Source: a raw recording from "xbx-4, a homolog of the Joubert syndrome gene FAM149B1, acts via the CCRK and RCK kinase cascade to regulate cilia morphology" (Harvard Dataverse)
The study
The authors film GFP-tagged XBX-4 in sensory cilia of live C. elegans, in amphid, phasmid and AWA neurons, in wild type and in mutants of dyf-18, which encodes the worm CCRK kinase. The movies were collected for kymographs and particle velocities.

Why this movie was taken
It is one of several recordings of a dyf-18 mutant head, imaged at the amphid cilia. Grey is XBX-4::GFP, inferred from the file name to be expressed from the xbx-4 promoter; dendrites and tissue autofluorescence may also be in the field. Single plane, one channel (488 nm), 512 x 512 px, 0.133 µm per pixel; 130 frames, 0.302 s apart, 0 to 39.0 s. Each frame averages three raw frames taken 100.7 ms apart. Gamma is 0.5, so the brightest spots may clip; there is no bleach correction. The stack was probably motion-aligned, so shifting black edges or whole-image jumps can be artefacts. No stimulus is recorded; age, immobilisation and orientation are unknown. The deposit includes recordings both used and not used for kymographs, so particle movement should not be assumed.

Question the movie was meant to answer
Where is XBX-4::GFP in dyf-18 mutant amphid cilia, and do any particles move along them, and if so how?

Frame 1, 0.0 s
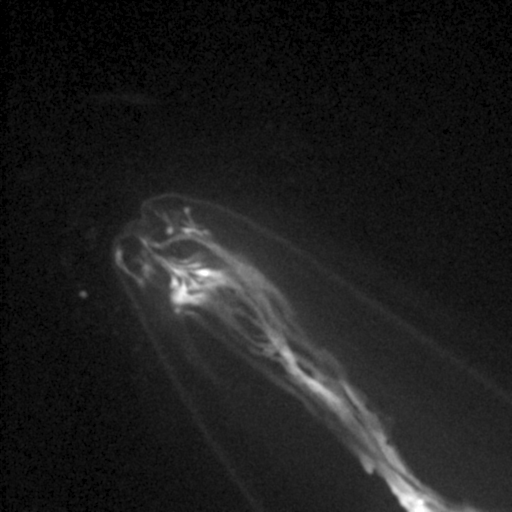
The amphids are the worm's main chemosensory organs. Each of the pair has twelve ciliated sensory neurons whose dendrites run forward to the nose and end in cilia: eight neurons send channel cilia toward a pore in the cuticle, while the cilia of the other four, including the wing cells, lie embedded in the glia (PMC13732483). In wild-type worms, kinesin-II and OSM-3 carry intraflagellar transport (IFT) trains outward from the ciliary base, and dynein returns them. From other work, DYF-18/CCRK acts with the kinase DYF-5 to restrain ciliary length and regulate IFT motors. Mammalian FAM149B1 has been linked to CCRK, so this recording asks where XBX-4 settles, and whether it travels, without DYF-18.

At this moment XBX-4::GFP fills much of the neurons rather than marking cilia alone: a continuous dendrite bundle runs back from the nose, brightening again far behind it. The protein is also concentrated behind the nose tip, where fine processes fan out and converge forward. These are probably dendritic endings and amphid cilia, though individual neurons and ciliary bases cannot be assigned in this plane. Isolated spots near the lips may belong to other sensory endings or autofluorescent tissue; the faint body outline is probably cuticle. A single frame cannot show transport, so any IFT-like movement remains open.

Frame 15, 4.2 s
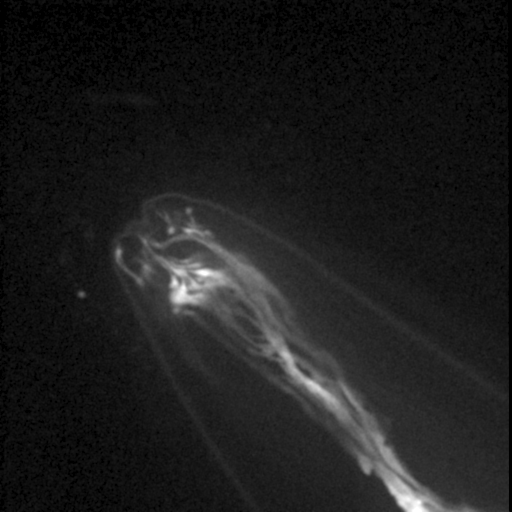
XBX-4::GFP keeps the same distribution over these four seconds: it remains concentrated in the fan of probable ciliary bases and dendritic endings behind the nose, with a continuous pool in the dendrite bundle. In wild-type amphid cilia, IFT trains travel at roughly 0.7 to 1.2 µm/s, so one could cover several micrometres in this time. No distinct punctum can be followed along the fine processes here, but dim or crowded trains could be lost against this bright, steady background.

A stable pattern does not mean the protein is immobile. XBX-4 could be anchored, or could be diffusing and exchanging with entry balancing exit; steady brightness cannot separate these. The dendrites and the spots near the lips shift by only a few tenths of a micrometre, in slightly different directions, which fits a slight head movement plus image alignment rather than transport. Whether losing DYF-18 alters this pattern needs the wild-type recordings.

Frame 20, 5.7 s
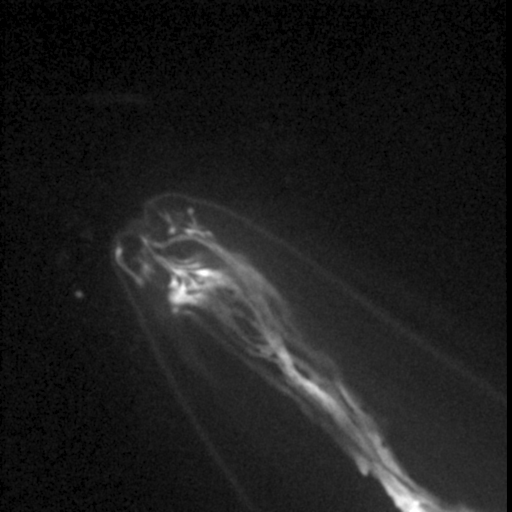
XBX-4::GFP stays where it was: concentrated in the probable dendritic endings and ciliary bases, and continuous along the dendrites. Over 1.5 s, an IFT train at wild-type speeds would advance about 1 to 2 µm, yet no punctum makes a consistent step of that kind along the fine processes. The dendrites also carry no discrete packet that can be followed; their brighter stretches persist where neurites bundle or overlap. That smooth signal would suit a soluble or evenly membrane-associated pool, but crowded dim carriers could look the same.

The small change is probably mechanical. The lip endings and the dendrites farther back shift by a few tenths of a micrometre in opposing directions, so the head probably flexes slightly, with frame alignment adding a shared shift. Such flexing could mimic or blur slow particle movement in a kymograph. The interval therefore adds no evidence for transport, but is too short to exclude infrequent trains.

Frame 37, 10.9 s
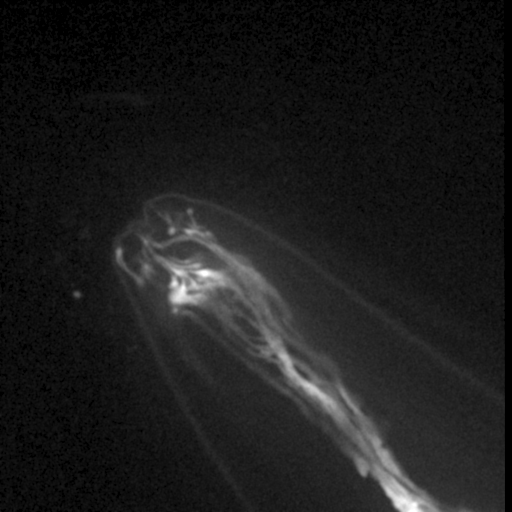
XBX-4::GFP again keeps its steady distribution. The probable ciliary bases and dendritic endings hold their concentrated pool, and the fine processes running forward to the nose keep the same bright and dim stretches. A train at wild-type IFT speeds could travel about 4 to 6 µm in these 5.2 s, most of the length of a typical amphid channel cilium, yet no punctum can be followed from the bases outward or back. Frequent, dim trains could still be missed at this sampling.

The persistent enrichment probably reflects retention near the bases, though many swollen, overlapping endings would also look bright without any binding. What does change is the bend of the head, which peaks in this interval: near 8.5 s the dendrites farthest back sit about 1.2 to 1.3 µm from their starting place relative to the lip endings, then ease back slightly, while the probable bases between them barely move. A spot outside the worm also slips about 0.2 to 0.3 µm with the image edge, so alignment is compensating for movement of the nose. This is tissue flexing, not particle transport.

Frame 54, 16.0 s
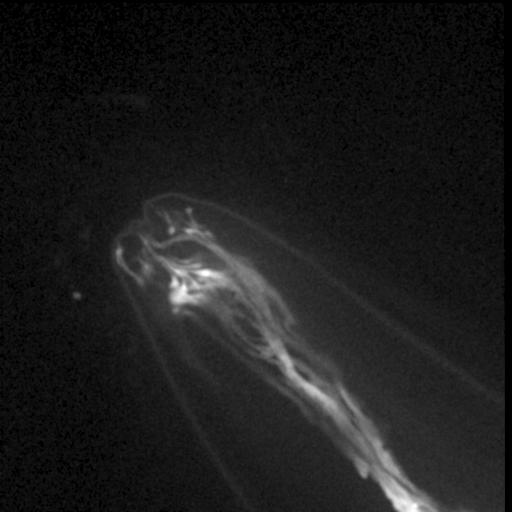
XBX-4::GFP keeps its overall distribution, while the dendrites behind the probable ciliary bases move slightly relative to the focal plane. The outer edge of the bundle sharpens from about 12 to 13 s and then stays crisp, ending in a small hook. Meanwhile, a neighbouring strand farther back becomes softer, and the gaps between fine dendrites on the other side of the bundle change shape. Such changes across several neurites at once fit a slight roll or depth shift of the head, perhaps driven by body-wall or pharyngeal muscle, better than cargo moving along one dendrite. A focus drift would look similar.

The fan of dendritic endings and the processes running to the nose stay almost unchanged, and no punctum can be followed along them in either direction. The basal enrichment therefore persists through the movement, but local brightness changes in these dendrites should not be read as XBX-4 redistribution.

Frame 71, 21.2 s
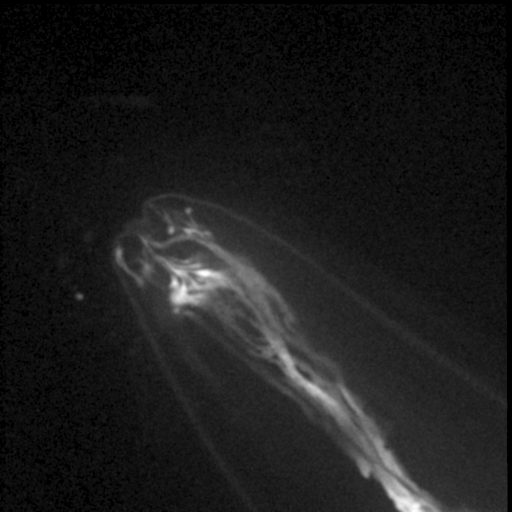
XBX-4::GFP stays concentrated in the probable ciliary bases and dendritic endings, and the fine processes ahead of them keep their shape and relative brightness. In wild-type amphid cilia, IFT trains leave the base every few seconds or faster, so several could have set out in these 5.2 s, yet no punctum can be followed toward the nose or back. XBX-4 may therefore be mostly held near the base or exchanging as a diffuse pool, though trains carrying only a few copies would be lost in the glow.

The head now begins to straighten. The dendrites farther back move about 0.3 µm relative to the nose endings, back toward where they started, reducing a bend of about 1.1 µm to about 0.8 µm. At the end of the interval the outermost strand's hooked end begins to soften as this relaxation carries it out of the focal plane. These changes reflect neurites moving with the tissue rather than XBX-4 leaving them.

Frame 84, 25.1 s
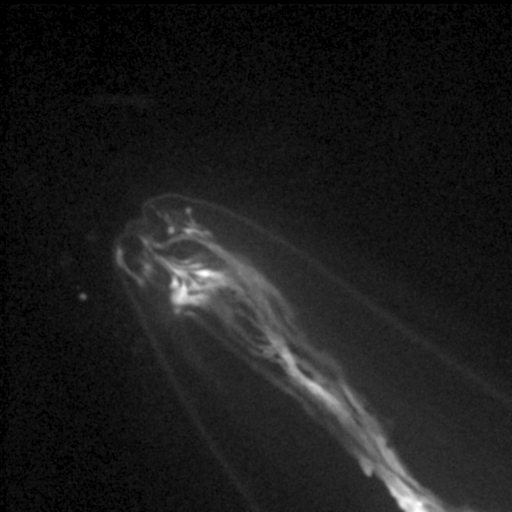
The head keeps straightening while XBX-4::GFP stays in the same places. The probable ciliary bases and dendritic endings remain nearly in register. The dendrites farthest back move about 0.4 µm back toward their starting place, and the spot outside the worm moves about 0.3 µm broadly the same way. Because alignment probably follows the bright nose, the simplest reading is that the nose is returning while the rear of the field stays nearly still. Relaxation of a small muscle-driven head bend could do this.

The outermost dendrite's hooked end blurs further into the bundle, continuing its slip from focus rather than showing XBX-4 loss.

A wild-type-speed IFT train could cover roughly 3 to 5 µm in these 3.9 s, but no punctum can be followed along the processes ahead of the bases. The basal pool's persistence fits retention or balanced exchange, and dim trains remain possible.

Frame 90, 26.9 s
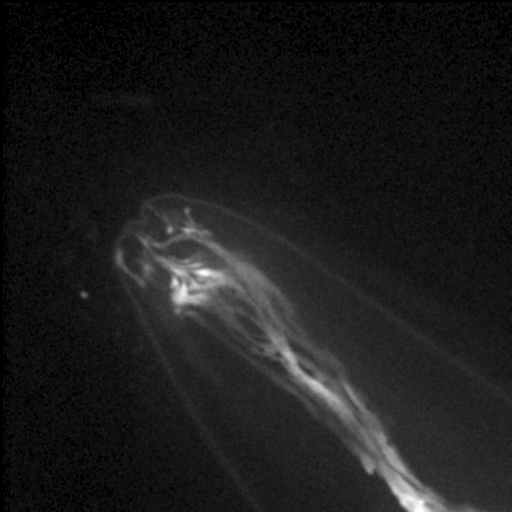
XBX-4::GFP stays in place while the head completes its return from the bend. The probable ciliary bases and dendritic endings keep their concentrated pool and nearly the same outline. The small lip endings shift about 0.2 µm one way, and the dendrites farther back shift about 0.3 µm broadly the other way, with the spot outside the worm moving slightly along with them. The dendrites now lie within about 0.1 µm of their starting place relative to the nose, so the movement was elastic and reversible. The endings are probably anchored to glia at the nose, so the dendrites would bend with the tissue as muscles pull and relax.

A wild-type-speed IFT train would advance about 1.3 to 2.2 µm in these 1.8 s, yet no punctum makes such a step along the fine processes or the dendrites. That does not mean IFT has stopped: dyf-18 mutants still build cilia, which become longer than normal (PMC9391949), so trains are probably still running with little or no visible XBX-4.

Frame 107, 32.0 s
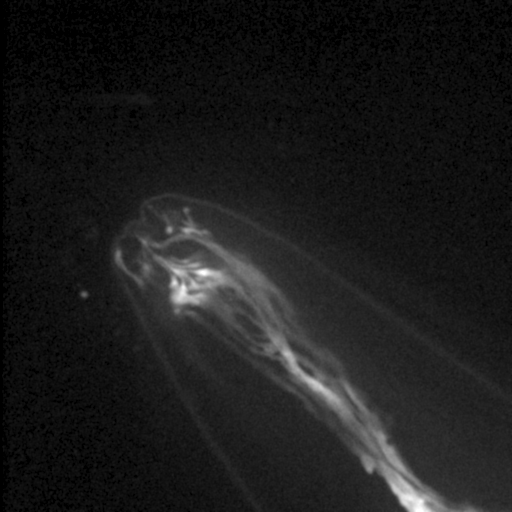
XBX-4::GFP keeps its distribution through a quieter stretch, with the head flexing less than before. The lip endings, the fan of probable ciliary bases and the dendrites behind it stay within about 0.1 to 0.2 µm of their earlier positions, and the fine processes ahead keep the same bright and dim stretches.

With so little tissue movement, this interval is a fairer test for transport. A train at wild-type IFT speeds could cover about 3.5 to 6 µm in these 5.1 s, yet no punctum can be followed toward the nose or back. Slow, directed movement of a large bright packet is also not evident, but dim trains over the bright pool remain possible.

The persistent signal at the endings shows that XBX-4 can reach them without DYF-18. Whether DYF-18 normally changes how much enters the cilia, or helps load XBX-4 onto trains, needs the wild-type comparison.

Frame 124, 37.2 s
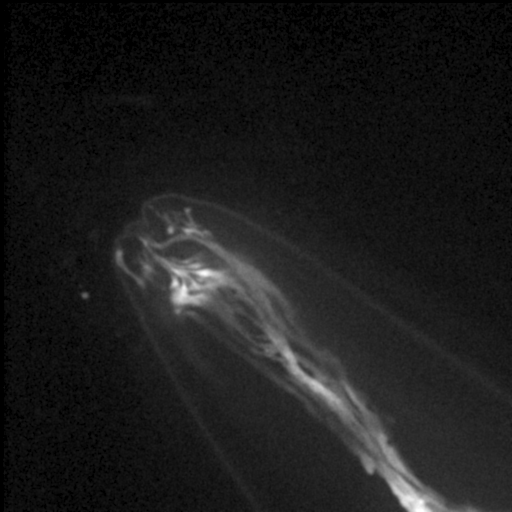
XBX-4::GFP shows no visible redistribution over these 5.2 s. The probable ciliary bases and dendritic endings keep their concentrated pool, the processes running forward to the nose keep their shape, and the dendrites stay filled. The lip endings, the probable bases and the dendrites far back all shift together by about 0.1 to 0.2 µm in roughly the same direction, so the head is no longer bending; this fits slight drift or alignment, not transport.

A train at wild-type IFT speeds could travel about 3.5 to 6 µm in this time, but again no punctum can be followed in either direction. Across some 37 s, the neurons therefore maintain a stable XBX-4 pattern without DYF-18, probably through retention, balanced diffusion or both. Abundant transgenic protein could also hide a small IFT-bound fraction. Bleaching the cilia and watching recovery would test exchange, and matched wild-type recordings would show whether DYF-18 affects it.

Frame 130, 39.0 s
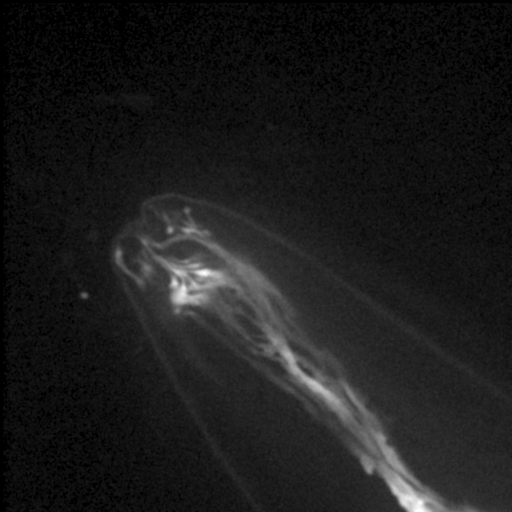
XBX-4::GFP does not visibly redistribute in these last 1.8 s. The probable ciliary bases and dendritic endings keep their concentrated pool, the fine processes reaching the nose keep the same bright and dim stretches, and the dendrites stay filled. The lip endings, bases and dendrites shift together by only about 0.1 µm, probably drift or alignment. A train at wild-type IFT speeds would advance about 1.3 to 2.2 µm, yet no punctum makes such a step.

Over the whole 39 s, XBX-4 thus reaches the dendritic endings without DYF-18 and holds a stable pattern, with no resolvable particle traffic. Its signal fades by about a tenth in endings and dendrites alike, which fits bleaching better than export. Following single processes and a dendrite stretch through the whole recording shows no directed track in either direction; regular traffic brighter than about a tenth of the local signal should have appeared. XBX-4 could be retained at the bases or exchanging by diffusion, and fainter trains may be hidden by the bright pool. Whether losing DYF-18 causes this pattern cannot be judged from the mutant alone.

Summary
Amphid neurons extend dendrites to the nose, where cilia sample the outside world. IFT motors normally carry cargo along these cilia, while DYF-18/CCRK helps restrain their length and regulate IFT. In this dyf-18 mutant, XBX-4::GFP fills the dendrite bundle and concentrates in a fan of probable ciliary bases and dendritic endings, with fine processes converging forward. That pattern is present at 0 s and persists through 10.9, 21.2, 32.0 and 39.0 s, while the signal fades by about a tenth, most simply through bleaching.

No punctum could be followed along the processes or dendrites. The protein may be retained, freely exchanging, or both; a stable pattern cannot distinguish these.

The visible change is mechanical. The head bends and straightens once: the rear dendrites shift relative to the lip endings, fastest between about 4 and 6 s, peak at about 1.2 to 1.3 µm near 8.5 s, stay displaced until about 16 s, and are back within about 0.1 µm by 26.9 s. A strand's hooked end comes into focus near 12 s and leaves it after about 21 s. Slight head bending or rolling, with alignment following the bright nose, explains this better than XBX-4 transport.

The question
The movie answers partly. For location, all frames from 0 to 39.0 s show XBX-4::GFP enriched in the probable ciliary bases and dendritic endings, present more weakly in the fine processes ahead and continuous along the dendrites. Without a base or membrane marker, exact ciliary compartments remain unassigned.

For movement, no directed particles are resolved, even when single processes and a dendrite stretch are followed for the whole recording with the head's motion removed. Regular traffic at about 0.9 µm/s would have been detected if each particle added about a tenth of the local brightness. This argues against bright, easily tracked trains, but not against dimmer, crowded or rare ones, so no velocity can be given. The same approach resolves no tracks in two wild-type recordings, where head motion is larger, so their absence here cannot be attributed to losing DYF-18.

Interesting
1. XBX-4::GFP extends far back along the dendrites as a smooth signal. Two wild-type recordings also show filled dendrites, so this pool does not require loss of DYF-18. It could be a soluble or membrane-associated pool supplying the cilia, or excess from the transgene. Confidence is high for the signal, low for its cause. Endogenous tagging and photobleaching of dendrites and endings would test this.

2. Here the endings far outshine the processes running forward to the nose, and other dyf-18 recordings also show bright endings. In the wild-type recordings, XBX-4::GFP remains bright to the nose tip. DYF-18 might help XBX-4 move from the base into the cilium, but head orientation, depth and the few animals could produce the same difference. Confidence is low. Matched single-neuron imaging with a base marker, normalised to a membrane marker, would test it.

3. Small dots on thin stalks near the lips keep their form throughout. They may be endings of other ciliated neurons, such as labial or cephalic cells, suggesting wider XBX-4 expression. During the bend they shift by up to about 0.65 µm relative to the amphid endings, so the sensory endings do not move as one rigid unit. Confidence is moderate that they are neuronal, low for identity. Cell-specific markers and a non-transgenic autofluorescence control would settle it.

